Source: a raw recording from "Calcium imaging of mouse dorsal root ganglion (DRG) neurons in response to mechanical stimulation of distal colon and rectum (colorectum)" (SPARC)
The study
The authors remove the mouse colorectum with its spinal nerves and T12 to S1 DRGs still attached, keep them in warm Krebs solution, and record which sensory neurons respond to mechanical stimulation of the colorectum (distension, mucosal shear) and to chemicals, and in which ganglia they lie.

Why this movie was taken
It is one of many recordings made to map and classify colorectal neurons, not picked for what it shows. It films an L6 DRG of a female, 18.5 weeks, zymosan group. VGLUT2 sensory neurons express GCaMP6f (brighter when calcium rises). The stimulus, read from the file name, is probably graded distension, steps from 15 to 60 mmHg; onset times are not recorded. Widefield, 175 frames over about 35 s (one in 12 kept, so brief events can be missed); scale not recorded. Top: fluorescence as deposited, reduced in size. Bottom: same field, aligned, each spot's rise over its baseline relative to its surroundings (black none, white 4%), lightly smoothed. The bottom panel hides field-wide changes; focus shifts, movement or debris can light it up, and rings or crescents there when tissue shifts are probably dust. Only a small share of the neurons serve the colon.

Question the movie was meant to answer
Do any neurons in this ganglion change their calcium signal during the recording, and if so which, when and how?

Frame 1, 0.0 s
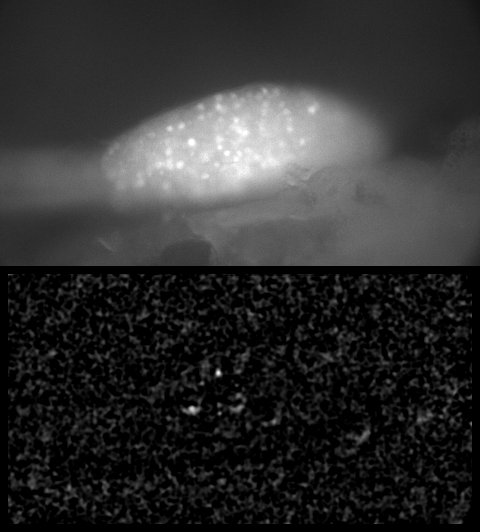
This L6 dorsal root ganglion holds the cell bodies of sensory neurons, each sending one axon that splits toward the periphery and the spinal cord. The few that serve the colorectum have endings in the gut wall. Stretch there opens mechanosensitive channels, and the spikes travel up the axon. When spikes invade the soma, voltage-gated calcium channels open and GCaMP6f brightens within a fraction of a second, then fades more slowly as calcium is cleared. The distension, probably stepped from 15 to 60 mmHg, should therefore reveal colonic neurons and their thresholds. Zymosan is used elsewhere to sensitise such afferents, but one ganglion cannot show that.

Dozens of somata already glow within the oval ganglion, beside the paler nerve or root at one end. That glow reflects resting calcium, indicator level and depth as much as activity, so a bright neuron is not necessarily firing. Most of the population sits at baseline. One compact spot coincides with a soma in the upper middle of the ganglion, which may be starting with raised calcium, from ongoing firing or an earlier response. Two broader, crescent-like patches, one over a very bright soma, could equally come from slight tissue shift. A single frame cannot separate these, and no response to distension can be claimed yet.

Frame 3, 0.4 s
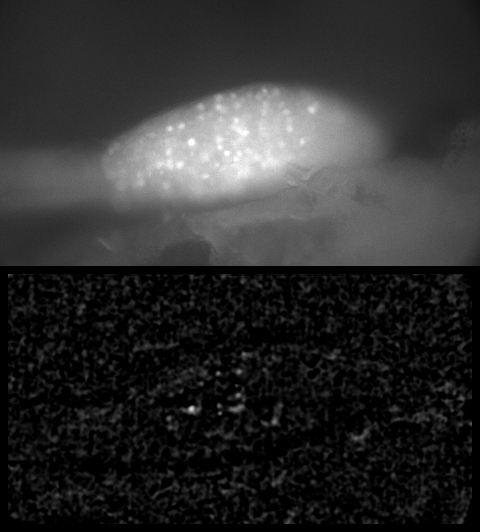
The neuron in the upper middle of the ganglion is losing its calcium signal: its compact spot dims at 0.2 s and is faint by 0.4 s, while the nearby patches hold. That order fits the tail of a transient that began before the recording, with pumps and exchangers clearing calcium and GCaMP6f releasing it. In other neurons GCaMP6f falls over a few tenths of a second after brief firing. This favours the "earlier response" reading over steady firing, but with no rise seen and only three frames, a small focus change at this soma remains possible.

The crescents keep their place and shape, including the one over the very bright soma. A brief transient would probably have begun to fade, so displaced tissue or sustained calcium are likelier. A few weak spots beside them stay close to the background flicker. No neuron shows a convincing new rise, so no distension response can be claimed.

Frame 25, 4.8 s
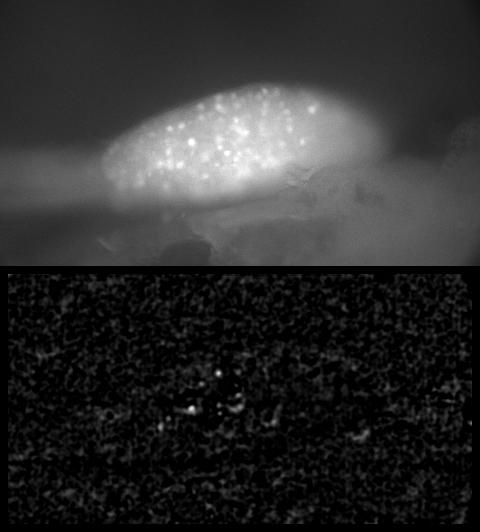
Two neurons now take up calcium on overlapping but different schedules. The one nearer the nerve end starts first: it creeps up from about 1 s, is faintly raised through 2.6 s, then climbs faster to its strongest near 4.2 s and is only slightly weaker at 4.8 s. The other, the same upper-middle cell that faded at the start, stays near baseline to 2.8 s, rises from about 3.2 s, peaks near 4.0 s and is still high at 4.8 s.

Climbs lasting one to three seconds suggest repeated spikes, each adding calcium before the last is cleared, rather than one spike. Because the nerve-end cell leads by about two seconds, a single shared drive such as one distension step is not needed; independent spontaneous firing fits at least as well. The upper-middle cell is evidently firing in bouts.

The crescents barely change and the ganglion lies still through both rises, so movement did not make them. Most other neurons stay at baseline.

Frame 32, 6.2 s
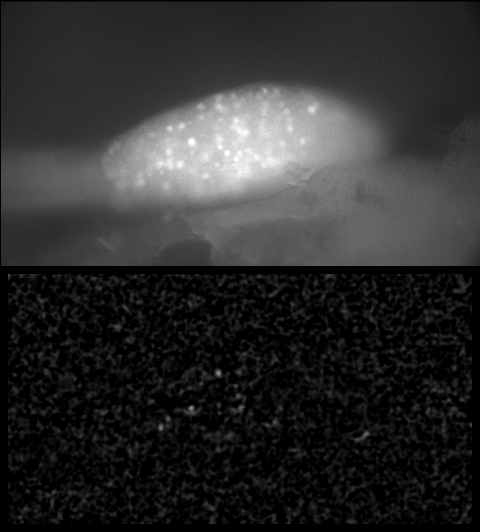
The ganglion is pulled sideways for the first time, and no neuron answers at once with a new calcium rise. It begins to shift at about 5.8 s, when the patch over the very bright soma and the crescents, including one outside the ganglion, weaken together; fixed dust in the light path, over which the tissue now moves, explains that shared drop better than neurons silencing together. Two other L6 distension recordings from this study, one from another mouse, shift at nearly the same time, whereas a shear recording of this same ganglion shows no such excursion. The shift is therefore probably the first distension tugging on the attached nerve.

The two neurons that rose together are losing calcium slowly. Both dim between 5.0 and 5.6 s and remain above their surroundings at 6.2 s, about two seconds after their peak. That is slower than the upper-middle cell's fall in the first second, so either a few spikes still arrive or a larger load takes longer to clear. Since both rose one to five seconds before the shift, that distension, if timed correctly, cannot have driven them.

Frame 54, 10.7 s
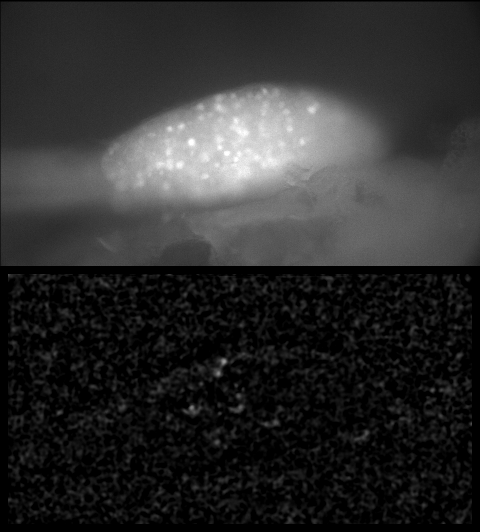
A third neuron, at the upper margin of the ganglion just above the upper-middle cell, begins to take up calcium. It is at baseline until about 8 s, weakly raised at 8.4 to 9.3 s and bright by 10.7 s, about two and a half seconds into the held shift that is probably the first distension step. A climb this slow suggests repeated spikes. The tissue barely moves over most of it, so displacement is an unlikely cause, although a response to the stretch would be a late one.

The upper-middle cell clears its calcium between 6.4 and 7.2 s while the tissue is held still, so its earlier rise and fall look like real activity. It is then darker than its own average, as expected of a cell that has fallen silent, until it brightens again from about 10 s; the tissue starts moving back at 10.5 s, so the end of that return is less certain.

The nerve-end neuron also finishes clearing: distinct at 7.0 s, faint at 7.6 s and near background after 8.4 s, about four seconds after its peak. The last drop coincides with a small shift.

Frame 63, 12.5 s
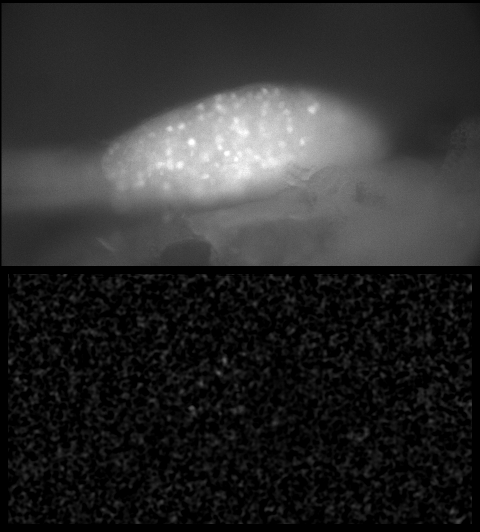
Two adjoining neurons hold raised calcium together, one at the upper margin and its deeper neighbour, the upper-middle cell. The marginal neuron stays high from 10.9 to 11.9 s, about 4% above its level at 6.6 to 8 s, when the ganglion lay in nearly the same place; other cells along that margin change by less than half a percent, so displacement does not explain it. The deeper cell strengthens after 10.9 s, outshines its neighbour at 11.7 s and is dimmer by 12.1 s. A short train of spikes could load and then partly clear calcium at that pace.

The ganglion has moved back most of the way toward its starting position by 10.9 s, probably because the first distension was released. Both cells outlast that release, so held pressure is not what sustains them. From 12.3 s the ganglion is pulled away again, and almost every bright patch drops together by 12.5 s, including the crescent outside the ganglion; that shared fall is movement, probably the start of the second distension step. The nerve-end neuron shows no clear return.

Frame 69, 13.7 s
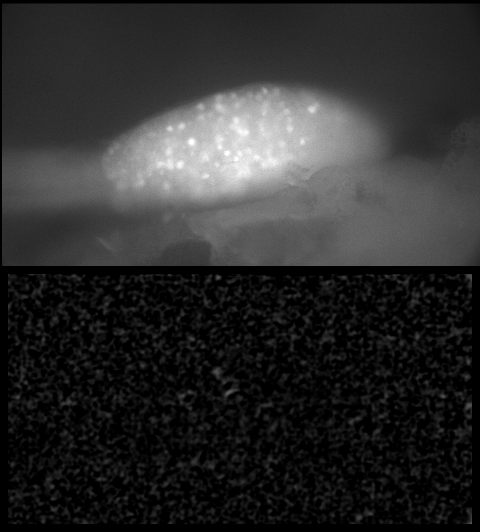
The upper-margin neuron loses most of its signal while its deeper neighbour keeps a raised one. The deeper cell is a compact, soma-sized spot, clearest at 12.9 to 13.1 s and only somewhat weaker at 13.7 s; its neighbour is weak by 12.9 s and almost gone by 13.7 s. Continued low-rate firing in one cell and extrusion after firing stops in the other would give that divergence.

The apparent new burst in the deeper cell is doubtful. It was already raised before 12.3 s, and the dip at 12.5 s and recovery at 12.9 s fall exactly while the ganglion is being pulled away, so movement may have interrupted a continuing signal. The same movement probably exaggerates the marginal cell's fall. Dust fixed in the light path now appears as paired crescents on the other side from before, confirming that the tissue has shifted past its average position.

This second, larger shift probably marks the second distension step. No further neuron brightens as it begins, and the nerve-end cell stays at baseline.

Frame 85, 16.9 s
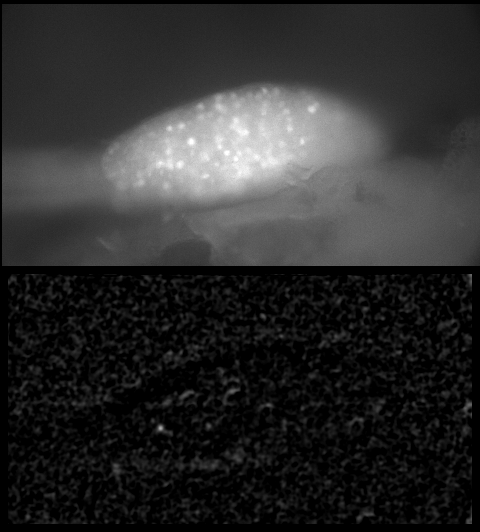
The neuron near the nerve end takes up calcium again. Its site is at baseline until 15.9 s, faintly raised at 16.1 to 16.3 s and by 16.9 s a compact, soma-sized spot, the strongest in the ganglion. It lies within a fraction of a soma width of the spot that rose near 4 s, so this is the same cell. A short train of spikes invading the soma could load it over about a second.

The ganglion is held almost still from 14.7 to 16.9 s, creeping by only a small fraction of a soma width. That creep can account for the dark band on the upper flank and the diffuse lower margin, but no other soma changes nearly as much as this one, so the rise is unlikely to be displacement. It comes nearly four seconds into the probable second distension step, late for a neuron driven by its onset, and this cell also fired before any shift.

The deeper upper-middle cell keeps a raised, fluctuating signal from 14.3 to 15.9 s, then fades, which fits firing that tapers off.

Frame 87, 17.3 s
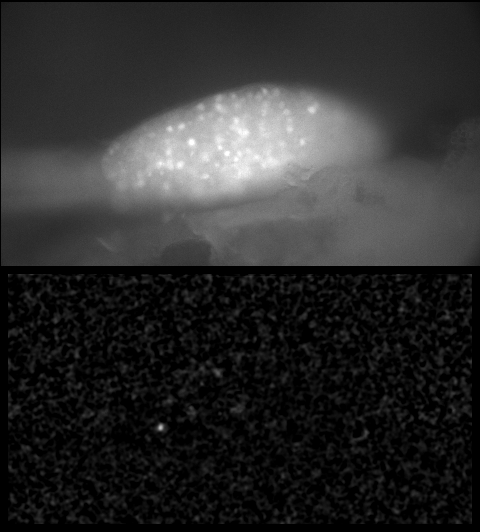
The neuron near the nerve end is holding its calcium up while the ganglion moves back, which makes its rise still more convincing. Its compact, soma-sized spot is at least as strong at 17.1 and 17.3 s as at 16.9 s. Over the same interval the dark band on the upper flank, the diffuse lower margin and the crescents within the ganglion nearly vanish. Had displacement produced the spot, it should have faded with them.

A single spike's signal would probably be starting to fall by now, so the plateau suggests that further spikes are topping up calcium, although 0.4 s is too short to exclude slow clearance. A fainter spot deeper in the ganglion fades with the shift and is probably displacement. No other neuron clearly joins.

The return of the tissue, about five seconds after it was pulled away, probably marks release of the second distension step. The published version of this preparation also holds each pressure for 5 s (PMC6513768). The cell started late in that step, so a link to pressure is not established.

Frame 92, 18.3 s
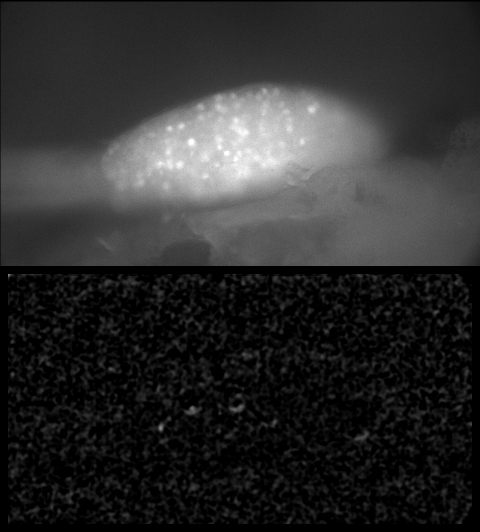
The neuron near the nerve end is losing a modest part of its calcium signal. Its spot is still strong at 17.5 s, dims in small steps from 17.7 s and is down to roughly 70% of its peak by 18.3 s. Firing may have slowed around 17.5 s, letting extrusion and buffering outpace entry, but a partial dimming cannot show that firing has stopped.

The ganglion now rests closer to its starting position, and the dust crescents, over the very bright soma and outside the ganglion, return together at 17.5 s on the side they first occupied and then hold. Within that held position the neuron goes on fading slightly, so some real clearance is likely, although the new position could account for part of the drop.

The upper-middle cell turns dark again by 17.7 s, below its own average, just as the tissue moves; silence after earlier firing fits, but movement may contribute. No other neuron joins as the probable second distension step ends.

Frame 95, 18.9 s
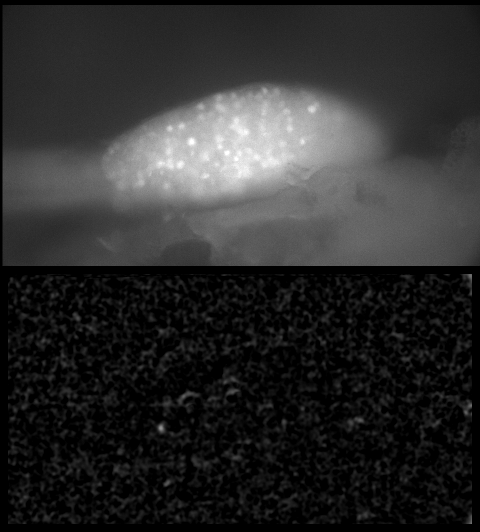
The neuron near the nerve end still holds raised calcium. Its spot is narrow at 18.3 and 18.5 s, then fuller and brighter at 18.7 s and still strong at 18.9 s. A few fresh spikes could have topped up calcium, but the recovery comes just as the tissue moves, so it may only be the soma returning to register.

The ganglion is pulled away a third time, farther than before. The dust crescents, including the one over the very bright soma, nearly vanish at 18.7 s and reappear at 18.9 s on their opposite side, as expected if the tissue moves through its average position. The neuron's spot stays compact at one site through this reversal, which supports real calcium elevation and means that part of its earlier dimming may have been displacement.

This third and larger pull probably marks the third distension step. No other neuron brightens as it begins, and the nerve-end cell was already active, so it does not count as a response to this step.

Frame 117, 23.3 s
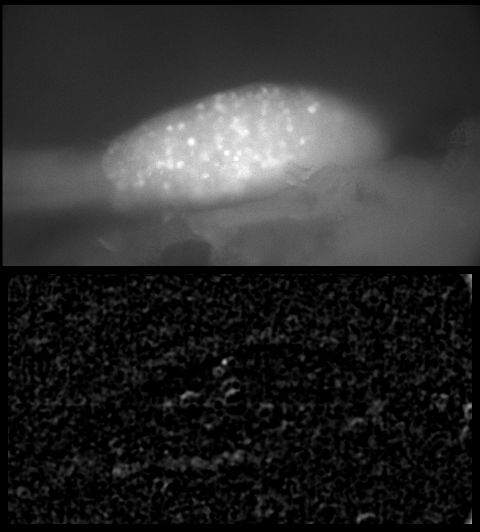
The neuron near the upper margin takes up calcium in the clearest transient so far. Its soma-sized spot is barely raised at 19.7 s, faint at 20.1 s, bright by 21.1 s, strongest around 21.7 to 22.5 s, about 6% above its earlier baseline, and dimmer by 23.3 s. It is the same cell that rose between 8 and 12 s. A spike train lasting a second or more would load the soma this way, with extrusion overtaking entry once firing slows. The ganglion is held still throughout and other cells on the same margin do not brighten, so movement is an unlikely cause.

Its deeper neighbour, the upper-middle cell, begins its own rise as the first fades: dark until about 22 s, it gains nearly 3% by 23.3 s, at first as a faint ring. With the tissue still, that is probably a second active neuron.

The nerve-end neuron falls to half its peak by about 21 s and nears baseline by 22.5 s. The marginal cell's rise follows the probable third distension onset by about a second, so stretch could have driven it, but it stayed low through the second step, which argues against a simple pressure threshold.

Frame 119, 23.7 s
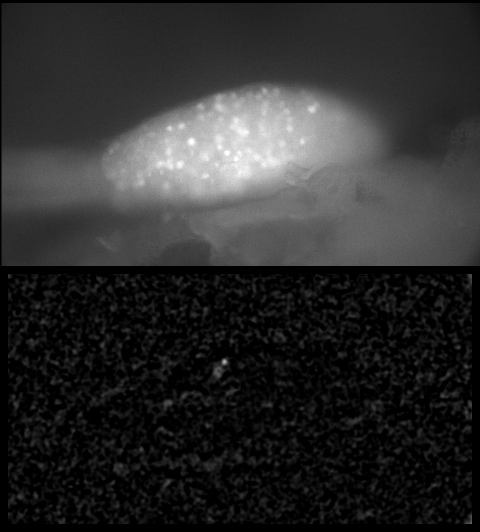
Both neighbouring neurons near the upper margin hold raised calcium as the ganglion swings back, which separates their signal from tissue movement. The marginal cell's compact spot stays in place with little loss of brightness from 23.3 to 23.7 s, while the crescents, including those over the very bright soma and outside the ganglion, fade sharply together as the tissue returns toward its average position. A displacement artefact should have faded with them. Slow extrusion of the earlier load, or a few further spikes topping it up, could both hold calcium there; 0.4 s cannot separate them.

Just deeper, the faint ring fills into a soma-sized patch and outlasts the crescents. That cell had begun to brighten before the tissue moved, so its own calcium rise is the likelier reading, although some blur from the active cell beside it remains possible.

The swing back probably marks release of the third distension step, so neither signal yet depends on held pressure. The nerve-end neuron shows no clear return.

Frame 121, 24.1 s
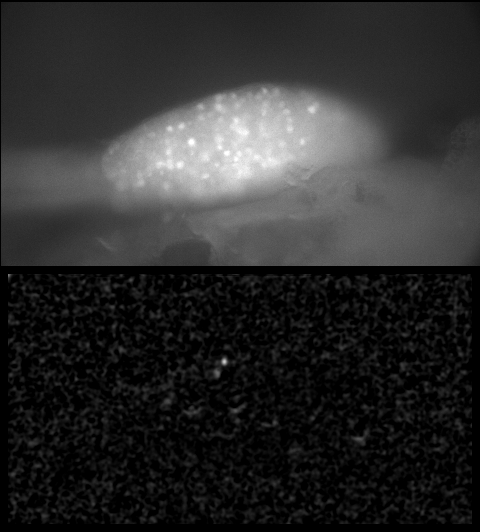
The neuron near the upper margin is still holding raised calcium about two seconds after its peak. Its compact spot persists from 23.7 to 24.1 s, and the slight brightening at the end is too small, against frame-to-frame flicker, to count as a new burst. Continued low-rate firing could balance extrusion, or a large load could be clearing slowly.

The weaker patch just deeper also persists, narrowing toward a small spot. Meanwhile the dust crescents within and outside the ganglion re-form by 24.1 s on the side they occupied at the start, so the tissue has passed through its average position. Both upper signals survive this reversal, which supports separate calcium rises in two neighbouring neurons, although the deeper one's changing outline may still include blur from the other. Both persist after the probable release of pressure. The nerve-end neuron stays near baseline and no other cell joins.

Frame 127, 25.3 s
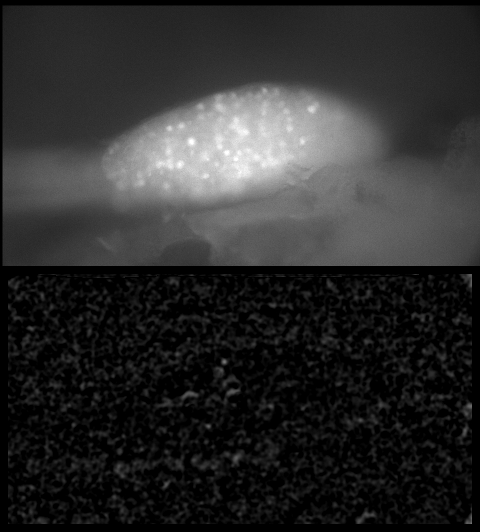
Both upper neurons hold their calcium until the ganglion is pulled away again, so their sudden dimming cannot be read as clearance alone. The marginal cell's spot is steady to 24.9 s, about 5% above its earlier baseline at a similar tissue position, then loses roughly half its signal in one frame at 25.1 s and is weak at 25.3 s. Its deeper neighbour stays as strong as before through 25.1 s and drops by 25.3 s. Extrusion usually works more gradually than that, and the ganglion starts to shift sideways at 25.1 s and makes its largest jump by 25.3 s, with the crescents returning on the upper side and a diffuse band appearing below. Movement therefore probably sharpened both falls, although some real loss of calcium is possible.

Before the jump, the tissue lay near its average position and both cells were bright, which supports two active neurons rather than blur from one.

This fourth and largest pull probably marks the last distension step. No further neuron brightens as it begins.

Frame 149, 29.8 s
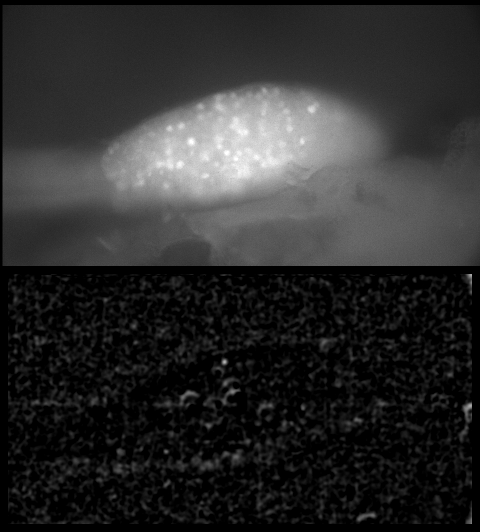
The neuron near the upper margin keeps a lower but still raised calcium signal through the probable final distension step, then begins to gain again. It stays about 2.5% above its earlier baseline from 25.5 to 28 s, dims briefly around 28.2 to 29.0 s and reaches about 4% by 29.8 s, some seven seconds after its peak. The nerve-end neuron fell to half its peak in three to four seconds after each bout, so leftover calcium alone is an unlikely explanation and intermittent spikes are likelier. The ganglion's edge also shifts slightly during this interval, but other cells on the margin do not brighten, so the late gain is probably real, if small.

Its deeper neighbour fades to a weak arc by 28.6 s while the tissue is held, as if its firing had stopped.

The crescents and diffuse lower margin stay strong because the ganglion is held at its farthest position, probably at the highest pressure. Even so, no other soma shows a clear calcium rise, so this step recruits no visible group of neurons. Faint spots toward the nerve end come and go without a clear transient.

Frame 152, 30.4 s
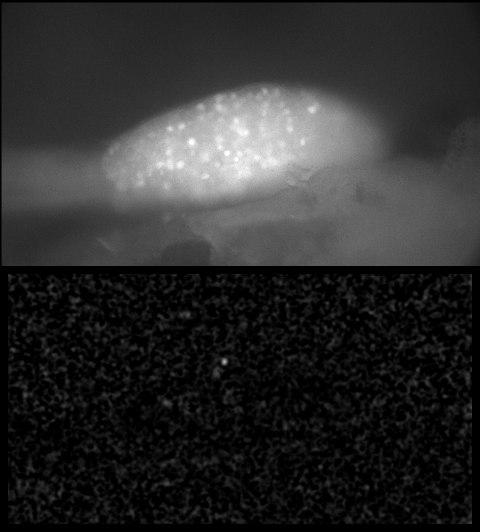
The neuron near the upper margin still holds raised calcium about eight seconds after its peak, and this interval is a good test of that. Its compact spot keeps its place and strength from 29.8 to 30.4 s, while the crescents, including those over the very bright soma and outside the ganglion, weaken and are almost gone by 30.4 s, along with the diffuse lower margin. The tissue is swinging back through its average position, so held displacement does not explain the signal well. Intermittent spikes replacing the calcium that is pumped out are likelier, though a slowly cleared load or a lasting focus change remains possible.

The deeper neighbour's arc becomes a weak patch as the tissue settles, so a modest calcium rise there is again plausible. A faint spot toward the nerve end from the very bright soma is barely above flicker. Small spots near the lower margin vanish with the shift and were probably displacement.

The swing back, about five seconds after the last pull, probably marks release of the final distension. The marginal cell does not fall with it, so its calcium is not tracking pressure closely.

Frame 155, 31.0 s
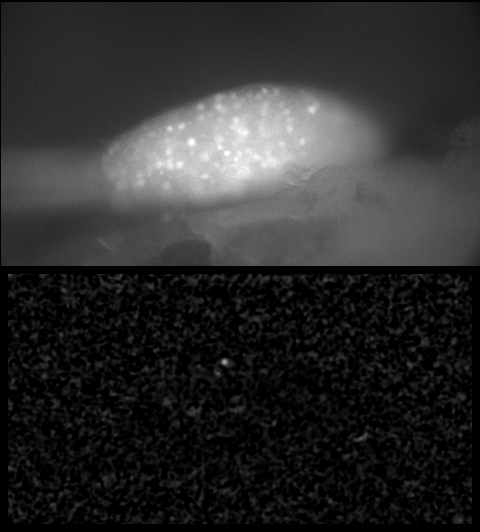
The neuron near the upper margin still holds raised calcium, now about nine seconds after its peak, with no sign of a new burst or final clearance. Its compact spot changes little from 30.4 to 31.0 s while the tissue settles: weak dust crescents return by 30.6 s over the very bright soma and outside the ganglion, on the side opposite their long-held position. The signal has now survived both directions of displacement. At this tissue position the cell is about 4% brighter than when the ganglion lay in a similar place near 7 s, so low-rate firing that balances extrusion, or a very slowly cleared load, is likelier than movement. The small extension beside the spot from 30.8 s is probably part of the shift.

Its deeper neighbour firms into a soma-sized patch at 30.6 s, then turns ring-like and fainter by 31.0 s. Its outline changes with the movement, so this particular change is uncertain. The faint nerve-end spot sinks into background flicker. No other neuron is recruited as the pressure is probably released.

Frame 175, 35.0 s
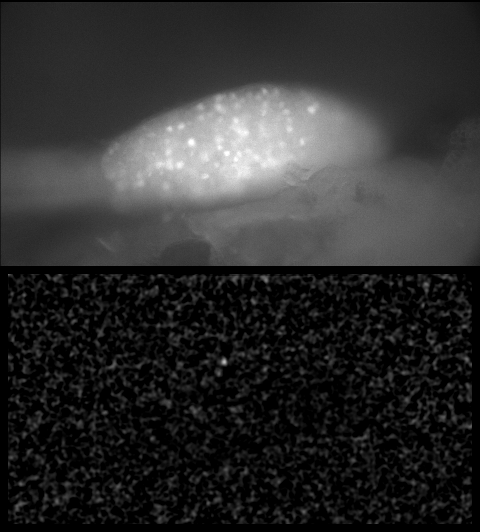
The neuron near the upper margin gains calcium once more, with the ganglion nearly at rest. Its compact spot brightens steadily from 31.4 s to about 33.4 s, when it is as strong as at its 22 s peak, roughly 6% above baseline, then loses about half of that by 34.2 to 34.6 s and remains raised at 35.0 s. Other cells on the margin stay flat, so the rise is real, although a slight sideways shift near 33.6 s may sharpen the fall.

Leftover calcium, or calcium leaking slowly from mitochondria, could hold a plateau but should not rebuild a full peak; renewed spiking is the likelier cause. The probable last distension ended about a second before this climb, so it may be spontaneous firing or an after-discharge, not a held-pressure response.

Its deeper neighbour fluctuates weakly at about 1% above its level near 7 s. The nerve-end neuron does not fire again.

Overall, three somata show convincing calcium changes: the marginal cell in three rises, the nerve-end cell in two, and the deeper upper cell in repeated bouts. None follows the four probable distension steps consistently.

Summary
An L6 DRG holds sensory cell bodies, a few of which serve the colorectum. Gut stretch opens mechanosensitive channels in their endings. Spikes that reach the soma let calcium in, GCaMP6f brightens, and the signal falls as calcium is cleared.

Most neurons here stayed near baseline, but three somata changed. A neuron toward the nerve end crept up from 1 s, peaked near 4 s and cleared by about 8.4 s; the same cell rose again from 16 s, peaked near 17 s and neared baseline by 22.5 s. A neuron at the upper margin rose three times, peaking near 12, 22 and 33.4 s, by about 4 to 6%, and was still raised at 35.0 s. Its deeper neighbour fell in the first second, rose near 4 s, was raised from about 10 to 16 s and rose again after 22 s.

The ganglion was pulled sideways four times, at about 5.8, 12.3, 18.9 and 25.2 s, each time farther, and held for about five seconds.

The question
Largely answered for which, when and how. Several changes came while the tissue was still: the nerve-end and deeper cells before 5 s, the nerve-end cell from 15.9 to 16.9 s, the marginal cell from 20.1 to 22.5 s and the deeper cell from 22 to 23.3 s. The deeper cell's changes near 10.7, 12.9, 17.7 and 25.3 s coincide with movement and are less certain.

The pulls probably mark the distension steps. Two other L6 distension recordings, one from a second mouse, move in the same four-step pattern; a shear recording of this ganglion does not. The published version of this preparation applies 15, 30, 45 and 60 mmHg for 5 s each (PMC6513768). Against that timing, no neuron responds like the low-threshold class, which fires at all four pressures, or the high-threshold class, which fires at 30 mmHg and above. The nerve-end and deeper cells were active before the first step. The marginal cell rose during the first and third steps, stayed low through the second and peaked again after the last. Spontaneous or irregular firing fits best; a weak or delayed stretch effect on the marginal cell is not excluded. Brief single-spike events could have been missed.

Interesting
1. Movement of the ganglion may record the stimulus. Dust crescents marked four graded, held shifts, probably because the filling colorectum tugged its nerves. I am fairly sure of this timing. Gut contraction is less likely: the published preparation already contains nifedipine, which relaxes smooth muscle (PMC6513768). Logging the pressure valve with the images would settle it.

2. Three neurons appear active without following the steps, and the nerve-end cell also brightened late in the shear recording of this ganglion. Ongoing firing after zymosan is one explanation; elsewhere, blocking the nerve with lidocaine silences inflammation-driven firing seen in DRG calcium imaging (PMC11017743). My confidence is moderate. Several minutes without stimulation, then lidocaine on the nerve, in zymosan and saline mice, would test it.

3. The two upper neurons are neighbours and sometimes bright together. Elsewhere, colonic inflammation increases gap-junction coupling between the glial envelopes of different DRG neurons and, less often, between neurons (PMC4602093). Their different timing makes tight coupling unlikely; shared input or blurred light also fits. My confidence is low. Confocal imaging at full frame rate, with and without a gap-junction blocker, would test it.

